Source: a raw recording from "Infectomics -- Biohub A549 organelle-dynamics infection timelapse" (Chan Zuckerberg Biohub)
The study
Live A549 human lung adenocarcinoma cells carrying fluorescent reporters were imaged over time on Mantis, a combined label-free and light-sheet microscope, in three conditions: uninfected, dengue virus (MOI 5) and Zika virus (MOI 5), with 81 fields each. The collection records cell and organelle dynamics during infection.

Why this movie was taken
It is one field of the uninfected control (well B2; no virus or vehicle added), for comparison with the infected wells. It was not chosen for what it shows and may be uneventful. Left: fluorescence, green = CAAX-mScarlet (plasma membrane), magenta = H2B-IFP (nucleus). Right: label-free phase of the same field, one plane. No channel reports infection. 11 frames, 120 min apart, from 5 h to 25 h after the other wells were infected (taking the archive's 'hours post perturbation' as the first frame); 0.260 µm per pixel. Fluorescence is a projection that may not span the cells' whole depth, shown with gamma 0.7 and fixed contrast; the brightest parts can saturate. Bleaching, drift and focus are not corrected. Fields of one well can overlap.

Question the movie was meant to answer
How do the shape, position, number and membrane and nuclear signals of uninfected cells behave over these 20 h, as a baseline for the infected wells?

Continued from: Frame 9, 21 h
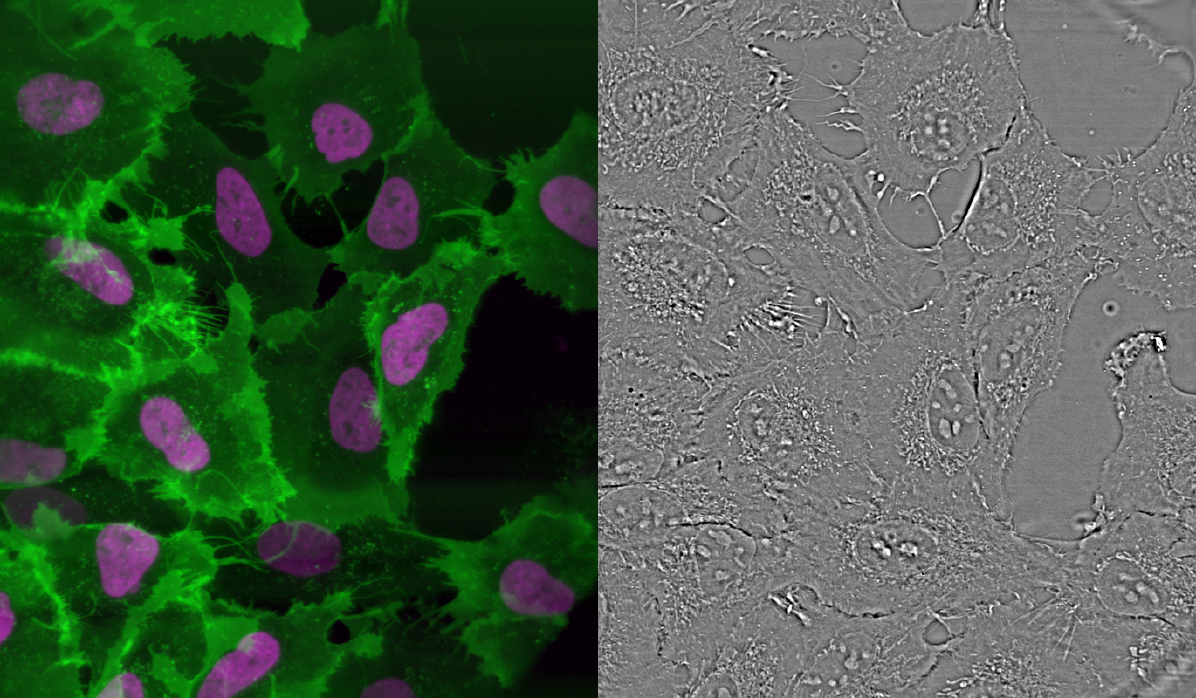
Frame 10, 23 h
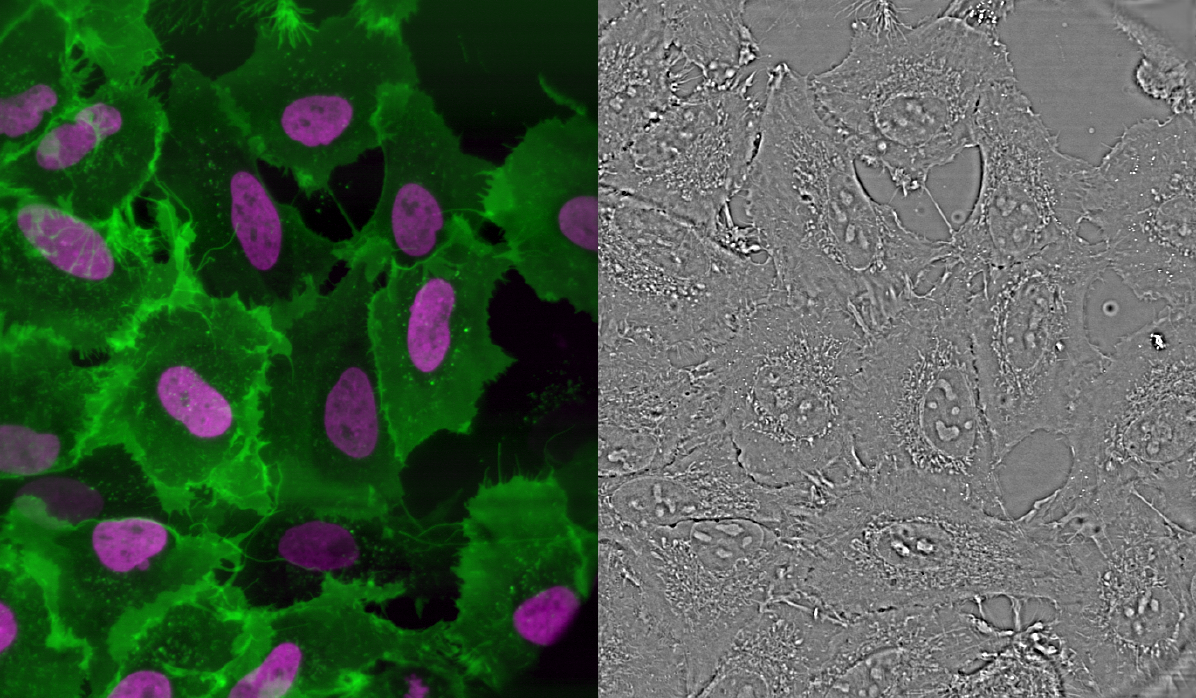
The island swings further toward spreading and sealing. The bilobed-nucleus cell turns its tapered tail into a broad lamella over open substrate, probably by renewed actin-driven protrusion, while its nucleus straightens and its waist becomes shallower. Its fringe no longer crosses the neighbour's nucleus, so that overlap has withdrawn. The upper probable daughter rejoins its left neighbour, but the gap beneath it widens from about 240 to 340 µm², a smooth, concave-edged hole still spanned by a thin tether. The comb of strands between the inner cells has largely gone as that gap closes.

In phase, the right-border cell spreads far into the open space, leaving only small holes. Its nucleus is clear there and carries H2B signal only just above background, a few per cent of a typical nucleus, so reporter-based counts would probably miss it.

At the bottom border, a coarsely granular cell with radiating fibres holds a small, condensed H2B mass with a lobed, chromosome-like edge, so it is probably in mitosis, though cut off and not safely distinguished from death. Two nuclei now lie at the upper left where one was evident. The fully visible one is about a quarter smaller than the earlier nucleus and they face each other across a CAAX-bright border, which suggests division, but entry from outside is also possible.

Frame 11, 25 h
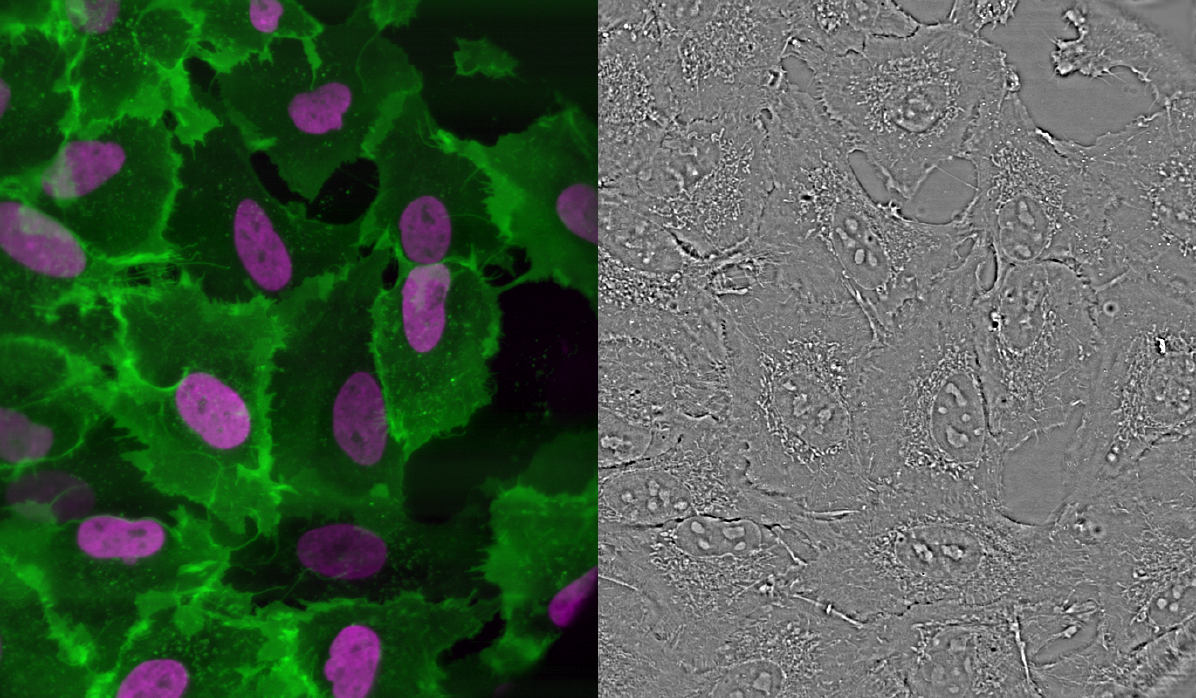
The island ends the series still sealing gaps and shuffling neighbours, with every nucleus that can be judged in interphase and only a few per cent of the field still clearly open, against about a third at 5 h. The upper probable daughter pushes a pointed lamella into the hole below it, nearly dividing it, while its smooth nucleus becomes notched, again probably deformation under local force. The right-border cell with very dim H2B has apparently covered the upper of its two remaining holes in phase, and another cell advances a ruffled front from the upper right.

The bilobed-nucleus cell shifts inward until its nucleus abuts its neighbour's, and CAAX signal now caps that end, probably an overlapping margin. At the left, strands over a nucleus have become a broad patch, also consistent with a mobile lamella. Nearby, parallel strands span a newly opened slit.

The rounding cell at the bottom border is no longer identifiable, so its fate is unresolved. Over 20 h, this baseline shows constant migration, spreading into open substrate, nuclear deformation that looks reversible, several probable divisions and no confirmed death.

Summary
A549 cells form a loose epithelial sheet in which each cell crawls, breaks and remakes contacts, and briefly rounds to divide. Throughout, the sheet spread into open substrate, which fell from about a third of the field at 5 h to a fifth at 11 h and a few per cent at 25 h, even while local gaps opened and closed. Cells slid past neighbours, pushed out lamellae and left CAAX-positive strands, probably retraction fibres, while their nuclei notched and smoothed. At 9 h a rounded cell cut off by the lower border held a condensed, lobed H2B mass, probably a mitosis. At 13 h one cell reached probable prometaphase, with a chromosome rosette, a rounded body and dense fibres, and a neighbour was probably in prophase. By 15 h four smooth, smaller interphase nuclei occupied their area, so both had probably divided and their daughters re-spread within two hours. Another cell rounded at 17 h with an intense H2B bar and blebbing; two interphase nuclei nearby at 19 h favour division over death. At 23 h a second border cell was probably mitotic. The sheet was filled by spreading, arriving cells and probable daughters. Probably actin protrusion and actomyosin contraction drove these changes, but neither was labelled.

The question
The movie answers partly. Shape and position changed in every interval: cells spread, tapered and swapped neighbours, commonly moving about 15 to 30 µm in two hours. Visible nuclei rose from roughly 14 at 5 h to 19 at 25 h, but cells crossed the borders, so this is not a growth rate. Three divisions within the field are probable (13–15 h, 17–19 h), with two more likely mitoses cut off at the border (9 h, 23 h) and one possible at the upper left (21–23 h). None was followed through anaphase, and no death was confirmed. CAAX kept marking ruffled edges, strands and puncta, and its typical cell signal fell by about a third. H2B stayed mostly smooth, apart from mitotic condensation; its median nuclear signal also fell by about a third, and by more than half in three other uninfected fields of the same well, most steeply early in two of them. The brightest nucleus lost about 70% by 19 h, whereas the low-H2B nucleus barely changed, so uniform bleaching alone does not explain it; reporter turnover or chromophore supply may contribute. Infected wells need this decline as their reference. One field cannot show an infection effect.

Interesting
1. Nuclei notch, become lobed and then smooth without fragmenting (11–13 h, 21–25 h). Crowding and cytoskeletal force could deform a compliant nucleus. I am confident that shapes change, less so that individual nuclei recover, because two-hour gaps weaken tracking. Faster imaging with lamin and actin labels, plus myosin inhibition, would test this.

2. CAAX patches and fringes come and go over nuclei (5–11 h, 17–25 h). Neighbours' lamellae probably overlap them, which could reflect weak contact inhibition of locomotion. Confidence is moderate; Golgi, endosomes or membrane folds may explain some patches. Three-dimensional stacks of mixed cells carrying different membrane colours, with a Golgi marker, would separate these.

3. A right-border cell with a clear nucleus in phase has H2B signal only a few per cent of a typical nucleus (21–25 h). It probably expresses very little reporter, perhaps through silencing, so H2B-based counts would miss such cells. I am confident that the signal is above background, less so that it is reporter rather than autofluorescence. DNA staining of the same field, unlabelled control cells and flow cytometry would test this.

